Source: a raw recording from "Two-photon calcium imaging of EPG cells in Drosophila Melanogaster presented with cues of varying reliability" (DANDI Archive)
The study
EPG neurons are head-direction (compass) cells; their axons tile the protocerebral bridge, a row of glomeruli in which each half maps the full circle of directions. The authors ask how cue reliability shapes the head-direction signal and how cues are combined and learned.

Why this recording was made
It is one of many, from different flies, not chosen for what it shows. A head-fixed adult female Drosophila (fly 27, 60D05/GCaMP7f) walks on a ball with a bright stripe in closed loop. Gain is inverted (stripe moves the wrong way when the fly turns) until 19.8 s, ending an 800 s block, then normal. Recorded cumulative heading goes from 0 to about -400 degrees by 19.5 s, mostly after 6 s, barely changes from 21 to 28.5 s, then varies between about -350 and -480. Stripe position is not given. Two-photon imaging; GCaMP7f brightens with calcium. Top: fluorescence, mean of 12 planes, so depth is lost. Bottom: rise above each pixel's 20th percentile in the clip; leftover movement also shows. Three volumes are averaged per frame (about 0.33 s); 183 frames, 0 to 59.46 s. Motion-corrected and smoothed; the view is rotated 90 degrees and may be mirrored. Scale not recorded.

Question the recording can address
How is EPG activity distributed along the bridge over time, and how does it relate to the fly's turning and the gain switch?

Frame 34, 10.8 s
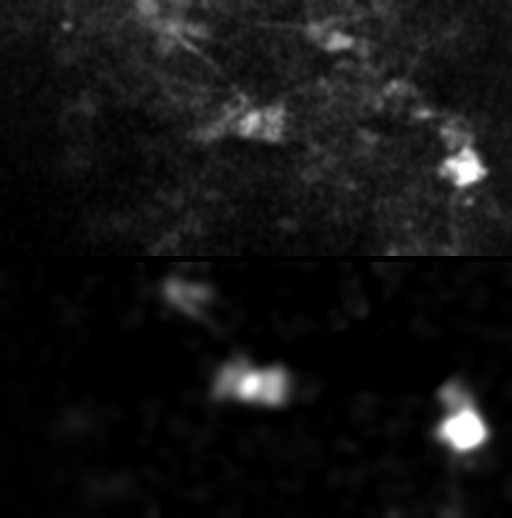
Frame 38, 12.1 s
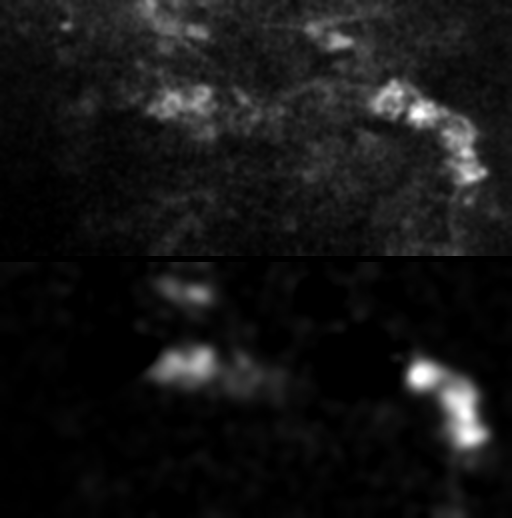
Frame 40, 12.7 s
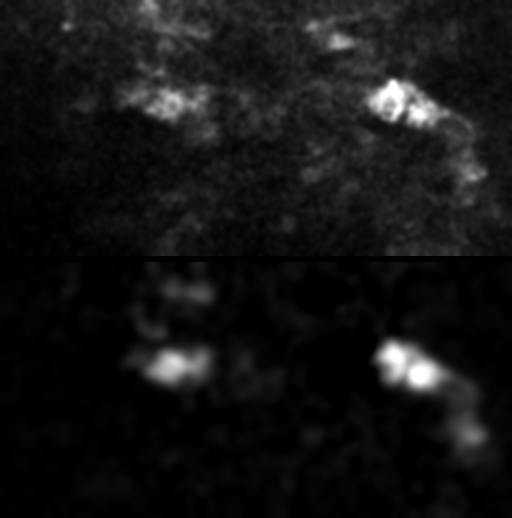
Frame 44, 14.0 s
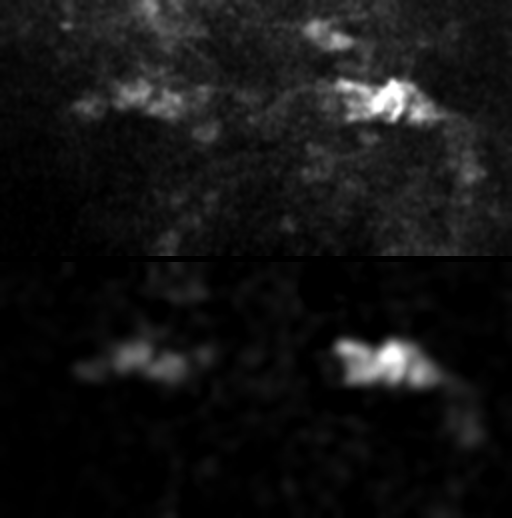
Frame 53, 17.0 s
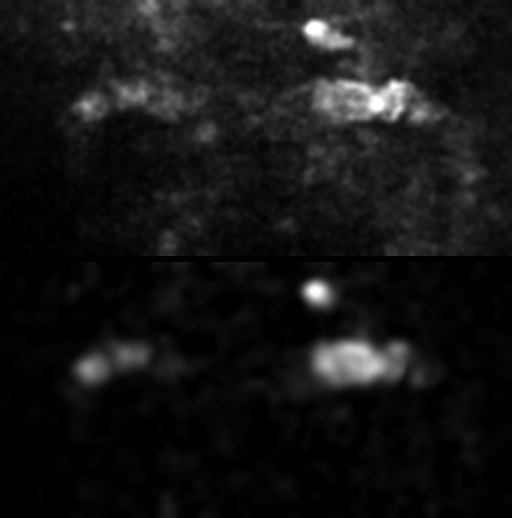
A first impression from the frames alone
The bump reverses its relation to turning while the fly keeps turning the same way. Frames plus the recorded heading: at 6 to 9 s the bump moves laterally in the brighter half, and from about 11 to 17 s it moves medially, in matched copies. The recorded turn has the same sign in both periods (107 degrees from 10.5 to 12.0 s). From 28.5 s onward the relation has the 6 to 9 s sense. Established knowledge: PEN input moves the bump with self-motion, and ring neurons pull it toward the visual cue. Inference: under inverted gain, control may pass from self-motion to the stripe within seconds, after nearly 800 s of exposure. This would mean cue weighting had not settled. The evidence is one event, and the early period rests on few heading samples.

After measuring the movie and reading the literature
Fly compass reverses while the fly keeps turning
In one fly near the end of a long session with a stripe that moved the wrong way, the compass signal first moved in the usual direction for the fly's turn and then, within seconds, moved the opposite way, although the recorded heading, sampled every 1.5 s, kept changing in the same direction.

The tests that would settle the cause cannot be run here: stripe azimuth, full-rate yaw and the remaining 780 s of inverted gain are absent. What follows is one event in one fly.

EPG neurons carry a compass bump that self-motion and visual inputs both push (established knowledge). Under inverted gain the pushes oppose each other, so the sign of bump motion relative to turning hints at which one dominates.

The sign change is seen. Bump-versus-heading slope is -1.46 at 4.5-9 s, +0.84 at 9-15 s and -1.05 in normal gain. It keeps its sign in either bridge half and when any one sample is left out, and under five other normalisations. Under normal gain, 0 of 15 overlapping large-turn windows in five flies reverse. Depth projection, 0.33-s averaging and excerpt-based baselines change the apparent size of the fast sweep, but did not change the sign.

After about 9 s the bump moves as an inverted stripe should, so stripe control is the likeliest reading of that half, although inferred stripe offset drifts from 40 to 128 deg by 18 s. The first half is undecided. Much of it is one fast sweep at 6.9-8.2 s, 58 to 170 deg depending on normalisation, starting with activity spread over the bridge (vector strength 0.23 against a normal-gain minimum of 0.53). That favours a slip. Against it, the whole-window slope overlaps ordinary self-motion tracking, the bump is not unusually dim, and just after the sweep it lies 115-130 deg from its starting stripe offset. The first reader's handover from self-motion to stripe is therefore nearly as likely as a slip. That cue weights 'had not settled' is untested.

One of five other movies (rec_15981915) also changes sign for the same turn direction, soon after inversion began and in the opposite order. There the bump ends at its old inferred stripe offset, so moving against the stripe may have been the other way round to the same anchor. The other four show no switch; one of them had no usable window. Loss of bump coherence is not a general mark of inverted gain either: four of six movies show more of it, one none and one less.

The nearest paper, the source (PMC12321575), reports heading-tracking and stripe-tracking flies and unpredictable bump dynamics early in the block. What is left as new is a single seconds-scale reversal late in the block.

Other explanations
1. Clean handover from self-motion to stripe in seconds (the first reader; about 35%). For: early slope near the normal-gain value, later slope near its mirror image. Against: before 6 s there is little turning to test, and much of the motion is one fast sweep. 'Weights had not settled' is untested: it needs the 800-s block.

2. Stripe out of view, or a half-relearned map ambiguous at one azimuth (about 15%). For: the two spread episodes, n=2, have similar headings modulo 360 (about -37 and -356 to -385). Against: if the stripe did not jump at the switch, later frames near that azimuth have a stable bump. Not testable without stripe position.

3. Hidden counter-turns between 1.5-s heading samples (about 7%). They could account for part of the 7-8 s sweep, but not for net changes across several samples.

4. Projection, averaging, normalisation or tracking artefact (about 3%). The 12-plane mean loses depth and the lateral tips are weak. The 0.33-s averaging and calcium decay blur fast motion, and could make a jump look two-lobed or broad. Baselines come from this 60-s excerpt, and the sweep size depends on them. None is expected to reverse the sign over 6 s in both halves, and the sign survived six normalisations and single-half tests. The excerpt does prevent knowing how common such events are in this fly.

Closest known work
Nearest: PMC12321575 (opened). Same data set and protocol; it reports heading-tracking flies, stripe-tracking flies and unpredictable early dynamics, summarised over minutes. Left as new: one measured change of sign within seconds, late in the block, in one fly.

PMC9729112 (passages read): the EPG bump often fails to track a rotating cue, attributed to conflict with self-motion. Open loop, no inverted gain.
PMC5440168 (passages read): large bump movements during small turns with impaired P-EN output; the authors speculate that reduced amplitude is the cause. Here the amplitude was not exceptionally low.
PMC10060160 (passages read): network gain covaries with reset speed in mouse head-direction cells. Another animal.
PMC11365315 (passages read): model going from averaging to winner-take-all with conflict.
PMC12724720 (passages read): EPG plasticity, a different test.

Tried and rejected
One rule for the whole inverted segment: self-motion fails by up to 388 deg and stripe by up to 234 deg in 4.5 s. Heading misalignment: correlation peaks at zero lag in normal gain. Image shift at most 1 px. Saturation 0.1% of pixels.

Rejected from my first draft: that the bump was dim; that the sweep is 170 deg irrespective of method (58-170); that it outran self-motion over the whole early window (slopes overlap normal gain); that the bump clearly returned to its old stripe offset (115-130 deg away just after the sweep). Low vector strength as a general sign of conflict: opposite in rec_15981915 and absent in rec_15981911.

The 20-s vector strengths for this fly differ little (heading 0.64, cue 0.49); splitting at 9 s gives heading 0.95 vs cue 0.62 before and 0.43 vs 0.84 after, but that split was chosen after seeing the data. Searches in checks found no report of such a reversal in open papers.

